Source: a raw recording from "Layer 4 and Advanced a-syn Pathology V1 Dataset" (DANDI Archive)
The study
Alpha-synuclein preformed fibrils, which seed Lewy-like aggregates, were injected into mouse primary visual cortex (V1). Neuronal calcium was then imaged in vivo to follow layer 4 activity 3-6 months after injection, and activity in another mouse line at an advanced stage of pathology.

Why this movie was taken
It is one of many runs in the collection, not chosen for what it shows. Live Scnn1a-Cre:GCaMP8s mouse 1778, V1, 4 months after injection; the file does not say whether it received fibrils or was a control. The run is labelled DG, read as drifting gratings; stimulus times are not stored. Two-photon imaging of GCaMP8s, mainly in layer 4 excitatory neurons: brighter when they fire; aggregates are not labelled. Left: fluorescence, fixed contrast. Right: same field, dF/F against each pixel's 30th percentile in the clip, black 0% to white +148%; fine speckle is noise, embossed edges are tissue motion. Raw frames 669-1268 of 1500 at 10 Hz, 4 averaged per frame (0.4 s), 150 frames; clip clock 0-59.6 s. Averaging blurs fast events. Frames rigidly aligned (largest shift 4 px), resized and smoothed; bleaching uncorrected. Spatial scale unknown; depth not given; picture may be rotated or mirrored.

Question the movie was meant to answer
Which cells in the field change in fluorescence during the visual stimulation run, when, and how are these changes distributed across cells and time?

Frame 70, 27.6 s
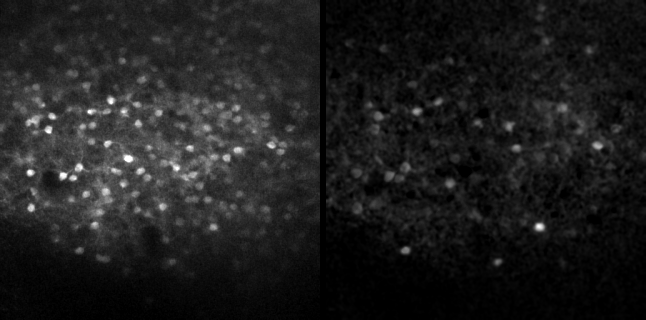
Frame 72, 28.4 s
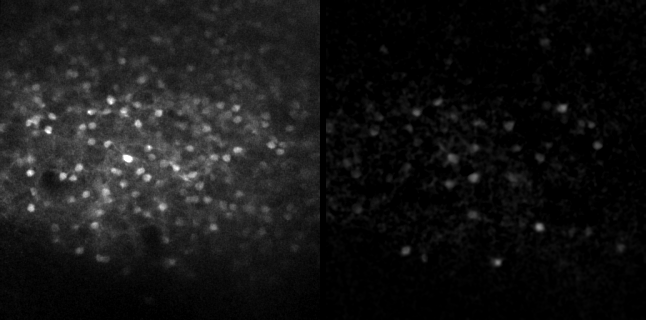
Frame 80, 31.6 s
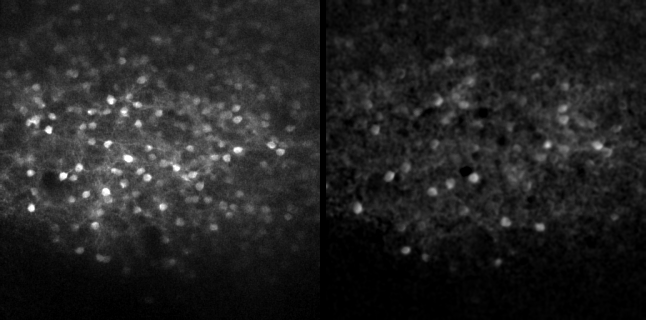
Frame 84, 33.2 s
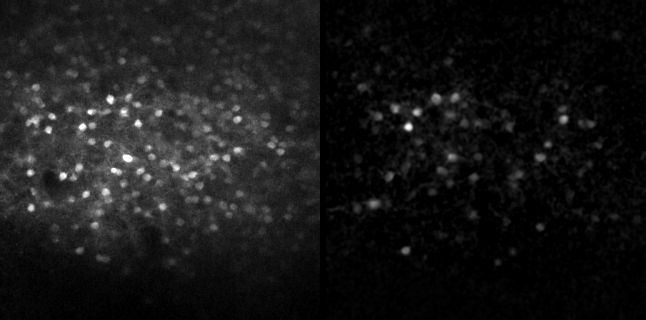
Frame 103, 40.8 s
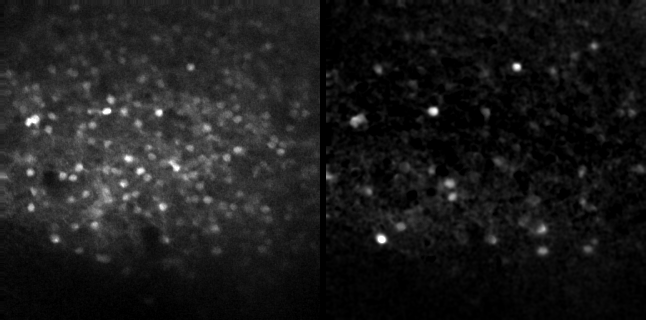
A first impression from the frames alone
Two adjacent central neurons swap active periods over tens of seconds. Seen: the central neuron is active repeatedly to about 20 s, is a dark hole while its adjacent neighbor is bright at about 25-32 s, and is active again by 46-58 s. The dark hole coincides with the broadest population rise, so lack of network drive does not explain it. Inference: local inhibition, opposite tuning or a state-dependent switch could silence one cell while its neighbor joins. The two somata almost touch, so a small sideways or depth shift that trades one for the other is the main rival. A bright quiet soma can also look dark in dF/F because haze is a smaller fraction of its baseline, so the raw drop matters; the notes report one.

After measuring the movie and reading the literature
One neuron goes quiet as its neighbour fires
In mouse visual cortex one busy neuron went quiet for about 15 seconds while the cell touching it gave its three largest responses; this happened once in one pair, the two cells often rise together at other times, and nothing here shows that one silences the other.

What could not be run comes first. There are no stimulus times, the clip holds 60 of 150 s, and the same cells were not found in this mouse's other runs. Everything below is one episode in one pair.

The central neuron did go quiet. Its haze-corrected signal averaged 478 in the first 20 s and 214 between 22 and 36 s, with steady surrounding haze. The soma touching it gave its three largest events in that window. Two bodies, with centres staying within a pixel, are present throughout, so one cell did not slide over the other. The black hole is darkened by the display; the fall in fluorescence is not produced by it.

The reading of a swap is too strong. At 6 of 8 smaller neighbour peaks outside the window, the central cell was higher than 1.6 s before. Its decline also came first: it was low from 19.6 s, while the neighbour first rose clearly at 24.4 s, and the slow opposition is strongest with the central cell leading by about 5 s. The neighbour had largely subsided by 33-36 s, with the central cell still low.

Focus is the main caution. Near 37 s the population pattern, background texture and sharpness change together, so the apparent return at 37-54 s is uncertain; a transient at 56.4-56.8 s shows real firing later. A smaller dip in sharpness occurred at 22-24 s, during the fall, and focus and background measures account for 49% of the central cell's variance. But sharpness was normal again at 25-36 s and the cell stayed at its floor. A depth shift is therefore unlikely, not excluded, as the cause.

Does adjacency matter? Over six movies 4 of 107 adjacent pairs were opposed, against 8.7 expected from distant ones. Evidence on the other side: before 36.4 s in this movie it was 4 of 21 against 11.7%, not significant (p 0.23); only 5.5% of cells are as opposed to the central one as its neighbour; and another opposed cell lies 21 pixels away. Significance of the pair's opposition ranges from below 0.01 to 0.07 with the null model.

The simplest account is two independently driven neighbours, as salt-and-pepper mapping leads one to expect, possibly with grating-linked inactivation like published offsembles. That is inference. Inhibition, a reciprocal state switch and fibril effects are untested. What remains new is only that the two cells touch.

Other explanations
Sideways shift trading the somata (about 2%). For: they nearly touch. Against: residual shifts at most 0.5 px, both bodies present in every bin.
Depth shift as the cause of the 20-36 s drop (about 6%). For: while A was falling, sharpness dipped to about 0.82 near 22-24 s and the third background component dipped at 20-23 s; local texture fell from 0.991 to 0.969-0.979; background, x-y and sharpness covariates explain 49% of A's variance and 22% of B's. Against: sharpness was back to 0.98-1.04 at 25-36 s while A stayed at 197-212; A's fitted width is unchanged; partial r remains -0.27 to -0.45. Depth shift as a contributor to A's level at 37-54 s: about 40% (local texture 0.897-0.955); a neuropil activity change could look similar.
Display only (about 1%). Against: corrected fluorescence more than halves.
Inhibition of A by B's group, or a reciprocal state switch (about 5%). For: strong slow opposition, the 4 of 21 excess, another opposed cell 21 px away. Against: order of events and shared rises. Untestable here: whether A dips at B's peaks inside the window (A is at its floor; r -0.08).
Stimulus-driven inactivation of A, as in published offsembles (about 10%). For: drifting-grating run. Against: tau of 3.4 s shows no active suppression by itself; the roughly 4 s rhythm carries only 6.6% of power.
Fibril pathology (about 1%): treatment unknown, aggregates unlabelled.

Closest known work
Nearest: PMC11015011 (opened, passages): some mouse V1 neurons are specifically inactivated during gratings ('offsemble') while others activate, spatially mixed. Same: one cell low while others are high during a grating run. Differs: many trials with stimulus times. Left as new: only that the low and high cells touch, in one episode of one pair.
PMC5078743 (opened, passages): salt-and-pepper orientation preference in layers 2/3-5 with weak vertical clustering; so differently tuned neighbours are expected. Differs: measured tuning.
PMC4974656 (opened, passages): weak spatial clustering of tuning. Differs: tuning, not epochs.
PMC5911487 (opened, passages): stimulating single pyramidal cells significantly suppressed very few others. Differs: causal stimulation, L2/3 read-out.
PMC8643497 (opened, passages): striatal fibril seeding raises whisking-linked correlations in S1. Differs: area and measure.
PMC7092962 (opened, passages): responsiveness rises toward layer 4; nothing on pairs.
PMC7318612 (abstract only): axial motion artefacts. PMC7618320 (abstract only): PV cells inhibit according to response similarity.

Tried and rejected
Rejected as sole cause: lateral displacement, bleed between somata, left-panel saturation (bypassed), bleaching (A recovers, field mean has no trend).
Depth: local texture test detects the change after 37 s (0.897) but only a small one at 20-36 s (0.969-0.979), and sharpness recovers while A stays low; the dip at 22-24 s means that depth is made unlikely, not excluded.
Projection, averaging, excerpting: a single optical plane, not a projection. Averaging 4 raw frames (0.4 s) cannot create a 15 s drop but blurs fast order, so the shared rises are not evidence of synchrony. The dF/F baseline makes the hole look darker; the fluorescence drop is independent of it. The 60 s excerpt of a 150 s run can make one chance offset look like a swap, and this is not excluded.
Stimulus locking: too weak to use. Adjacency: no pooled excess (4 of 107 vs 8.7) and an insignificant excess before 36.4 s (4 of 21). Null models disagree.
Correction to my first draft: four cells besides A, not five, fell by more than 30%.

